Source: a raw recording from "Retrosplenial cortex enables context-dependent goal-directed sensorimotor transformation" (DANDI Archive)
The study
Thirsty head-fixed mice learn to lick for water within 1 s of a brief single-whisker deflection, but only in one of two background noises, which alternate every 20 trials; licking after a tone is always rewarded. The authors ask how context changes the flow of cortical activity from sensation to movement.

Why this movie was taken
It is one of many widefield sessions, not chosen for what it shows. Left dorsal cortex of an awake mouse is seen through the skull; GCaMP6f in layer 2/3 excitatory neurons (line inferred) brightens with population calcium. Single cells are not resolved. One dF/F panel, black -2.2% to white +4.5%, each pixel's 25th percentile subtracted; blood volume, motion and bleaching uncorrected. Anterior right, lateral up, midline at bottom; top right corner is outside the brain. Pixels 27.8 µm before 2x enlargement; 200 frames, 0 to 29.85 s, each averaging 15 raw frames (0.15 s). Events: 2.9 s whisker, brown noise (rewarded context), no lick; 10.7 s whisker, no lick; 20.0 s whisker, pink noise (unrewarded), lick ~20.3 s, no water; 26.4 s tone, lick ~26.7 s, water. Other movements unlisted. Approximate atlas positions (x from left, y from top, %): whisker S1 (36,42), whisker S2 (34,26), auditory (26,18), tongue/jaw S1 (61,41), tongue/jaw M1 (74,52), anterolateral motor (80,66), whisker M1/M2 (70,81), retrosplenial (43,90).

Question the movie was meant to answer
Does cortical fluorescence change around the stimuli and licks, where and when, and does it differ between trials?

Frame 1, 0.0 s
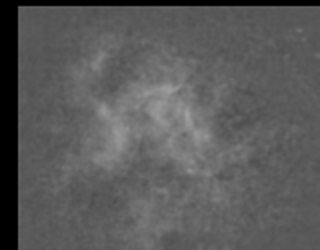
The dorsal cortex of this awake mouse shows weak, patchy ongoing activity, with no task stimulus for another 2.9 s. Modest GCaMP6f elevations, up to about 1.6% above each site's low reference level, lie in and around somatosensory cortex: just medial to and behind whisker S1, between whisker S1 and tongue/jaw S1, and just medial to tongue/jaw S1, with a small one near auditory cortex. Lateral frontal motor cortex stays close to the reference level, while whisker M1/M2 and retrosplenial cortex are only slightly raised. This could reflect spontaneous activity or unlisted whisking or posture changes; the thin curved edges follow vessels, so some contrast is probably haemodynamic or from motion.

Each pixel pools calcium from many layer 2/3 excitatory cells and their processes, and GCaMP6f outlasts the spikes by some hundreds of milliseconds. In other work, a whisker deflection reaches whisker S1 and S2 through brainstem and thalamus, then engages whisker motor cortex, and activity spreads over tongue/jaw, anterolateral motor and limb areas as the mouse prepares to lick, largely with its anticipatory movements [PMC8285666]. Here the same deflection deserves a lick in brown noise but not in pink, whereas a tone always does. The movie therefore tests where sensory activity stops and where it accompanies action, though one trial per condition cannot establish a context effect.

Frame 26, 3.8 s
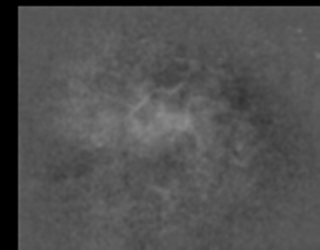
A large part of somatosensory and frontal cortex becomes active together around the first deflection, but the rise begins before the stimulus. Whisker and posterior somatosensory cortex is below its baseline at 2.3–2.6 s; then by 2.7 s GCaMP6f is already rising in anterolateral motor cortex, around whisker M1/M2 and between whisker and tongue/jaw S1. Limb and tongue/jaw S1 join by 2.9 s, and the activity climbs smoothly to its peak at 3.15 s, about 0.2 s after the deflection.

The peak, about 3.4%, is just medial to tongue/jaw S1, probably in limb somatosensory cortex, whereas whisker S1 gains only about 0.7%, no more than in many unprompted rises. A whisker volley may therefore have added to the last part of the climb, but cannot have started it. An unlisted movement or a spontaneous change of state, with feedback from the limbs, is the likelier source. Earlier fluctuations near this site, around 0.8–1.5 s, were weaker.

The response is brief: by 3.8 s most of it has gone, leaving a modest patch between the whisker and tongue/jaw areas, while lateral frontal cortex dips below baseline. No lick followed, so brief activation reaching frontal cortex was not enough to produce one here.

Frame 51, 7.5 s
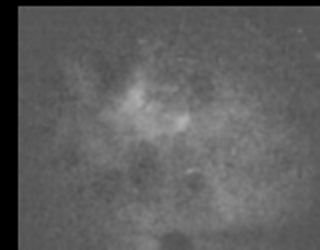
The cortex does not stay quiet after the missed whisker trial: after a lull of about half a second, with most areas at or slightly below baseline by 3.9 s, activity again shifts among somatosensory and motor areas with no task event. By 4.7–5.0 s GCaMP6f is modestly raised across much of the hemisphere, strongest in medial cortex between retrosplenial and whisker M1/M2, probably hindlimb or trunk sensorimotor cortex. At 5.7 s whisker S1 is brightest instead; activity is broad again at 6.3 s, then weak in whisker S1 at 6.9 s.

By 7.5 s whisker S1 and a patch just medial to tongue/jaw S1 are bright, while the earlier medial site has dimmed. Whisker M1/M2 has been modestly raised for most of the time since 4.5 s, so it does not simply follow whisker S1. Joint whisker sensory and motor activity would fit self-generated whisking, and the medial patches limb or postural movement, but spontaneous cortical fluctuations could look similar. Whisker S1 can therefore brighten without a deflection, so single-trial responses must be judged against this changing background.

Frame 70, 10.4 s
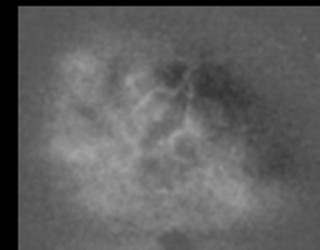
Limb and orofacial sensorimotor cortex fires a burst, then activity passes to posterior, medial and whisker cortex, still with no task event. At 8.0 s GCaMP6f is high across tongue/jaw S1 and the tissue medial to it; it peaks at 8.1 s, above 3%, in probable limb cortex. An unlisted limb, jaw or face movement could explain this, and the site overlaps that of the activity around the first deflection. It is fading by 8.4 s, and by 9.0 s both the cortex between whisker and tongue/jaw S1 and part of posterior cortex are below baseline.

Posterior cortex, probably visual and parietal areas, rebounds by 9.3–9.4 s. At 9.6 s whisker S1 and medial cortex join, within a brief rise that also lifts frontal areas. Whisker S1 peaks at 10.05 s, when whisker M1/M2 is raised as well. Lateral frontal cortex from tongue/jaw S1 to anterolateral motor cortex meanwhile falls below baseline from 9.9 s, so posterior-medial and orofacial areas are active in opposition. That dip probably reflects reduced firing, though delayed blood-volume absorption after the 8.1 s burst could deepen it. By 10.4 s it is lifting, except lateral to tongue/jaw S1.

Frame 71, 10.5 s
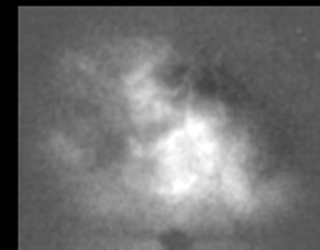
Limb sensorimotor cortex switches on abruptly, and it does so before the second whisker deflection at 10.7 s, so the stimulus cannot be the cause. Within one 0.15 s step, GCaMP6f goes from modest to near or beyond the top of the display range between tongue/jaw S1 and medial cortex, probably spanning forelimb and hindlimb areas. Whisker M1/M2, anterolateral and tongue/jaw motor cortex rise less, by about 1%, and so does cortex just in front of whisker S1, while posterior cortex fades slightly. Only a patch lateral to tongue/jaw S1 stays below baseline. The rise is too fast for blood volume, and tissue outside the brain does not shift, so synchronous layer 2/3 firing is the better explanation.

An unlisted limb or postural movement, perhaps with whisking, is the likeliest source, through motor output and sensory feedback; in other work, spontaneous whisking comes with small whole-body twitches [PMC13326863]. A spontaneous burst is possible. The peak lies close to that of the activity around the first deflection and of the 8.1 s burst, which suggests a recurring limb event. The coming deflection will land on strongly active limb cortex, making any whisker-evoked response hard to separate.

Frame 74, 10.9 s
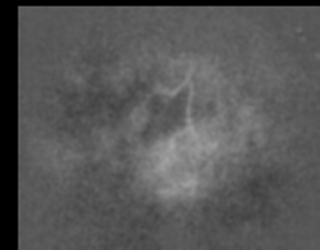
The burst in limb sensorimotor cortex peaks and collapses around the second whisker deflection, leaving no distinct whisker response. At 10.7 s GCaMP6f concentrates just medial to tongue/jaw S1, probably in forelimb cortex, and exceeds the display range. Tongue/jaw M1 and anterolateral motor cortex reach their own brief peak of about 2% in the same frame, while whisker S1 is already dimming. By 10.8 s the burst has fallen sharply, and by 10.9 s a medial remnant persists, while cortex around whisker S1 and near whisker M1/M2 is at or slightly below baseline.

The 10.7 s frame may straddle the deflection, so sensory input could have added to the final rise, but the burst began earlier. Such a rapid fall suggests that layer 2/3 firing stopped almost together and the indicator then decayed; blood absorption may have steepened it. Ongoing inhibition or movement-related gating could have masked the whisker volley.

Both brown-noise deflections thus arrived on activity already rising in limb and frontal cortex, and neither drew a lick. Lateral frontal cortex also peaked without a lick, so its activation alone does not signal one.

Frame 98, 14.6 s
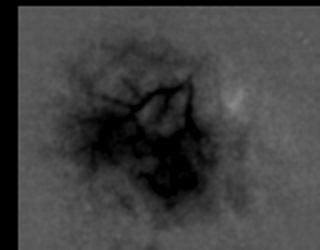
Limb and orofacial sensorimotor cortex falls silent, fires another long burst, and its blood supply then probably responds. At 11.25–11.4 s, 0.6–0.7 s after the last burst, limb cortex, whisker S1 and medial frontal cortex drop about 1% below baseline without dark vessels, which suggests a pause in firing, while a rim of lateral frontal cortex stays slightly raised. By 11.9 s GCaMP6f climbs again in sensorimotor and frontal cortex, with a separate patch near auditory cortex and S2, and peaks above 3% just medial to tongue/jaw S1 at 12.2 s. It stays raised in limb cortex to about 13.4 s. Paired edges along vessels, also present in the corner outside the brain, show that the preparation shifted at 12.8–13.8 s, supporting a body movement; no stimulus or lick is listed.

Surface vessels over limb cortex begin to darken by 13.4–13.5 s, and by 14.6 s they are broad and dark, as is tissue from behind whisker S1 to limb cortex, beyond the display floor. This branching pattern fits functional hyperaemia: active tissue dilates its arterioles and the added haemoglobin absorbs light. The shorter 8.1 and 10.7 s bursts were not followed by dark vessels 1–2 s later, so longer activity or the movement itself may matter. Firing may also have fallen, but this trough cannot be read as inhibition. A small patch lateral to tongue/jaw M1 remains raised.

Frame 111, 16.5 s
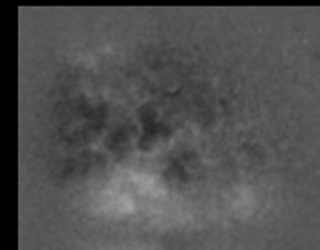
The trough deepens and then resolves, and blood volume could account for much of it. At 14.7–15.0 s nearly all of somatosensory and limb cortex falls below the display floor, including the tissue between vessels that was less dark at 14.6 s. By 15.2 s much of that tissue has recovered while the vessels stay dark. A GFP mouse in this dataset, whose signal cannot report calcium, shows the same dark branching vessels and broad tissue troughs of about 3% after licking, with falls and recoveries nearly as fast. Speed alone therefore does not prove a lull in layer 2/3 firing. The tissue recovering before the vessels makes one possible, but haemodynamics alone remains a fair reading.

The tissue near tongue/jaw S1 recovers first; limb cortex dips again at 15.5–15.6 s, and whisker S1 and posterior cortex stay low until after 16.2 s. The vessels fade by 16.2 s, as expected if they return to resting calibre.

GCaMP6f rises modestly near auditory and in frontal motor cortex at 15.9–16.1 s, then abruptly at 16.5 s in posterior-medial cortex beside retrosplenial, with a smaller rise around whisker M1/M2. With no listed event, this is probably spontaneous or movement-related activity resuming.

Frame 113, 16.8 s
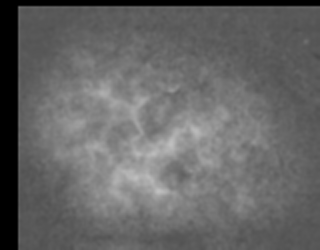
Activity that began in posterior-medial cortex and around whisker M1/M2 now recruits most of the hemisphere in about 0.3 s, in sequence. By 16.6 s GCaMP6f has risen through limb cortex to tongue/jaw S1 and lateral frontal motor cortex, while parts of whisker S1 and posterior cortex are still low. By 16.8 s those areas and the region around S2 have joined, as the medial patch beside retrosplenial levels off. One limb patch medial to tongue/jaw S1 stays comparatively low.

No stimulus or lick is listed, so whisker S1 joins late without a deflection. The order could reflect a spontaneous wave, carried by corticocortical and thalamic connections. Arousal or an unlisted movement could also recruit areas at staggered times.

The spread is too fast for blood volume alone, and nothing shifts outside the brain. Branching vessels that darkened earlier are again brighter than nearby tissue, but no more so than before the first darkening, so they have probably returned to their resting state.

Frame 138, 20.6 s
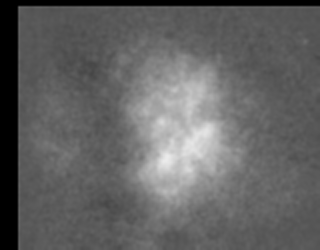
The mouse has now licked in the unrewarded context, a false alarm, and its limb and orofacial sensorimotor cortex is strongly active, from before the lick. GCaMP6f begins to rise in limb cortex and around whisker M1/M2 at 20.1 s, just after the 20.0 s deflection. By the frame starting at 20.25 s, about when the lick is listed, it has surged to about 4% medial to tongue/jaw S1, with tongue/jaw S1, whisker M1/M2 and frontal motor areas raised too. A faint flicker outside the brain fits a body movement. Whisker S1 itself barely changes. Limb cortex peaks at 20.4 s; by 20.6 s frontal and whisker motor areas are fading, while limb and tongue/jaw S1 stay high. Tongue feedback cannot have started the rise; motor preparation and limb movement, triggered by the deflection or coincident with it, are likelier, with tongue and jaw feedback adding later.

The preceding wave stayed broad to about 17.4 s, centred on posterior and limb cortex at 18.0 s, split into posterior and lateral orofacial patches by 18.6 s, returned briefly in posterior-medial and limb cortex at 18.9–19.4 s, then subsided. By 20.0 s most cortex was near its usual level, so this deflection, unlike the second, met a quiet limb cortex. That quieter state may have helped, but one trial cannot show it.

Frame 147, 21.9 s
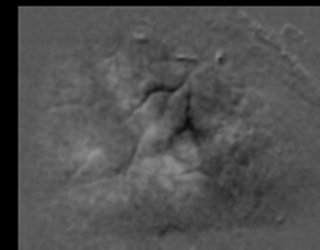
Limb and orofacial sensorimotor cortex keeps firing well after the false-alarm lick, and its blood supply then appears to respond. GCaMP6f brightens again at 21.0 s, 0.7 s after the lick, most sharply in a small medial limb focus, so indicator decay alone cannot explain the persistence. Continued licking or limb movement is likely; the absence of water cannot be isolated as a cause.

Whisker S1 and the area between it and S2 join at 21.0 s, and posterior cortex, probably visual or parietal, by 21.3 s, while tongue/jaw S1 fades. Limb cortex remains the strongest, near 3%, until 21.6 s. Whisker S1 thus joins too late for a simple deflection response, perhaps through whisking. Sharp paired edges from 21.3 s to the end of the interval, extending outside the brain, show the preparation shifting, which supports movement.

By 21.9 s limb activity has largely collapsed and a branching vessel beside tongue/jaw S1 is dark. As at 14.0 s, this fits functional hyperaemia, though motion sharpens other vessel edges. Medial frontal cortex also dips, from reduced firing, blood absorption or both.

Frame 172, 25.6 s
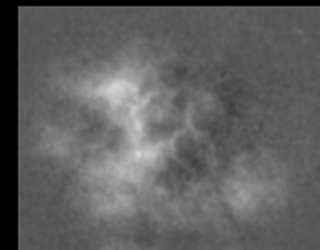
With no task event, the cortex moves through alternating posterior and frontal states while the blood response after the lick subsides. Lateral frontal and posterior-medial cortex brighten again briefly at 22.2–22.5 s, while surface vessels are still dark. Limb and medial frontal cortex then fall far below baseline, lowest at about 22.95 s; both hyperaemia and reduced firing may contribute. Limb cortex recovers by 23.6–23.7 s, but medial frontal cortex stays low.

GCaMP6f rises around whisker S1 and in tongue/jaw S1 at 23.7 s, sparing a patch just behind whisker S1. By 24.4 s posterior and limb cortex are suppressed without dark vessel outlines, and whisker S1 had dropped by more than 1% within 0.15 s, so a firing pause explains this better than blood volume. Lateral frontal cortex is slower to fall, and by 25.1 s an arc from anterior orofacial cortex to just in front of whisker M1/M2 is modestly active.

By 25.6 s the pattern has largely reversed: GCaMP6f peaks between whisker S1 and S2 and returns in posterior-medial cortex and around whisker M1/M2, while orofacial cortex dips at 25.4–25.5 s and is only partly recovered. Whisking could explain this pairing, though a spontaneous wave could too. Vessels are again brighter than nearby tissue, as they were at rest earlier.

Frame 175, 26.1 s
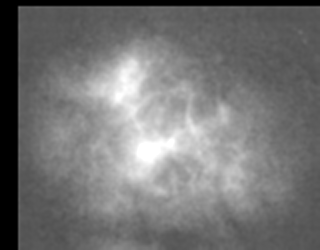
The cortex bursts into broad activity before the tone is due at 26.4 s, so the tone cannot be the cause. By 25.8 s GCaMP6f surges together at two sites: the zone between whisker S1 and S2, and a medial somatosensory focus, probably hindlimb or trunk, which exceeds the display range. Linked body maps in S1 and S2 could explain this pairing, and 0.15 s steps cannot show which led.

By 25.9 s activity extends forward from the medial focus through limb cortex to frontal motor cortex, while posterior and lateral orofacial cortex stay low. By 26.1 s both have risen, with a small patch between tongue/jaw S1 and M1. Staggered recruitment at this speed fits layer 2/3 firing spreading through cortical and thalamic connections, with an unlisted postural or whisker movement a likely trigger, although nothing shifts outside the brain.

Orofacial cortex is therefore already active before the tone, so this activity could be mistaken for part of the tone or lick response.

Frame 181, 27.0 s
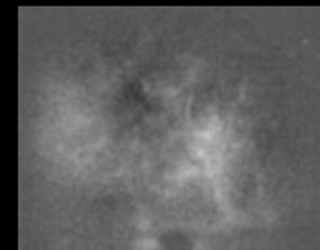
Limb sensorimotor cortex fires a strong burst between the tone and the rewarded lick, then falls largely quiet. The pre-tone foci have faded by 26.3 s; GCaMP6f then rises again across most of the hemisphere at 26.4 s, about when the tone starts. By 26.6 s a broad limb area exceeds the display range, with whisker S1, posterior and frontal cortex raised less and a small focus near S2. No distinct auditory-cortex response stands out.

The burst precedes the listed lick at 26.7 s, so tongue feedback cannot have started it. Tone-triggered arousal and postural preparation probably drive it, and a faint flicker outside the brain, much weaker than at 13 s, is compatible with a small body movement. The burst overlaps the limb sites active around the unlicked first deflection and at 10.5 s but is larger and reaches more medially, probably into hindlimb cortex, so limb activity is not specific to licking.

By 27.0 s modest activity remains medial to tongue/jaw S1, running toward whisker M1/M2, and in posterior cortex, while cortex at the front edge of whisker S1 dips below baseline. This fall comes sooner after the lick than in the false alarm, but one trial cannot tie it to water.

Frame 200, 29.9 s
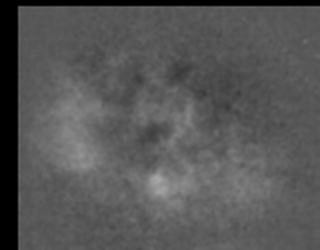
Limb and orofacial cortex stays depressed after the rewarded lick, while activity passes to posterior and whisker areas. By 27.4 s posterior cortex and a patch medial to tongue/jaw S1 are the main areas still raised. By 27.9 s that patch has gone and branching vessels are dark, 1.3 s after the burst, so hyperaemia probably follows intense limb activity here too. It could also hide activity from drinking, so low tongue/jaw signal does not show that licking stopped.

At 28.5 s GCaMP6f peaks just medial to whisker S1, probably at the border of somatosensory and parietal cortex. By 28.9 s whisker S1 and whisker M1/M2 are raised together without a deflection, which suggests whisking. At 29.1 s the active zone stretches from whisker S1 to medial, probably hindlimb, cortex. It fades by 29.4 s, as lateral frontal cortex dips again; by 29.9 s only modest posterior and medial activity remains.

Fluorescence therefore changes around stimuli and licks, but equally large unprompted changes prevent these single trials from isolating a context effect.

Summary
Layer 2/3 excitatory cells across the dorsal cortex fire in coordinated, shifting patterns, linked by thalamic and corticocortical connections and probably driven largely by the mouse's own movement and arousal. Task events fall on top of this activity. A broad sensorimotor rise began at 2.7 s, before the 2.9 s deflection, and peaked 0.2 s after it. A limb burst began by 10.5 s, before the second deflection, and had largely collapsed by 10.9 s. Similar limb bursts at 8.1 and 12.2 s, and the recruitment of most of the hemisphere at 16.5–16.8 s, had no listed event. Limb and orofacial cortex rose from 20.1 s, before the false-alarm lick, and stayed active to 21.6 s. Limb cortex was strongly active between the tone and the rewarded lick (26.6 s), although broad activity had already appeared at 25.8–26.1 s.

Blood flow probably answered some bursts: vessels darkened at 13.4–16, 21.8–23.6 and 27.6–28.1 s, but not after the 3.1, 8.1 or 10.7 s bursts. Firing pauses may have deepened some troughs. By 29.9 s only modest posterior and medial activity remained.

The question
Partly. Fluorescence changes around stimuli and licks, mostly in limb and neighbouring orofacial sensorimotor cortex: peaking about 0.2 s after the first deflection, from 20.1 s around the false alarm, and at 26.6 s before the rewarded lick. Trials differ: only the pink-noise deflection met a quiet limb cortex and was followed by a new rise, while the second left no distinct response by 10.9 s and the tone none in auditory cortex. Whisker S1 showed no distinct response to any deflection. However, the activity at 2.7 and 10.5 s precedes its stimulus, and that at 8.1, 12.2, 16.8 and 25.8 s has no listed trigger. Movement, blood and prior state are therefore confounded with stimulus and lick. One pink-noise trial, which also contained a lick, cannot show a context effect, and 0.15 s frames cannot resolve the first steps from sensation to movement.

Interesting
1. Limb cortex, rather than whisker or tongue cortex, dominates the largest bursts, with or without licks (about 3.1, 8.1, 10.5–10.7, 12.2, 20.4 and 26.6 s). It may report postural or forelimb movement accompanying arousal or licking; in other work limb areas join the spread before licking, largely with anticipatory movement [PMC8285666]. Confidence is moderate for the location, low for the cause. Test: film paws and body, regress movement out, and map limb areas by stimulation.

2. Surface vessels darken about 1–2 s after some bursts, mainly the long ones accompanied by movement, and later only return to their earlier appearance. A GFP mouse in this dataset shows similar dark vessels and tissue troughs of about 3% after licking, so much of these dips need not be neural. Confidence is moderate for hyperaemia. Test: interleave a haemoglobin-sensitive wavelength and compare burst length and movement with the darkening.

3. Lateral frontal or orofacial cortex is often low when posterior or medial cortex is active (9.9–10.2, 25.5, 28.5–29.4 s), and broad recruitment can begin posterior-medially (16.5–16.8 s). These may be alternating network states that alter sensory responses. Confidence is low to moderate. Test: correct for blood, measure lagged correlations over the session, and ask whether pre-stimulus state predicts licking within each context.

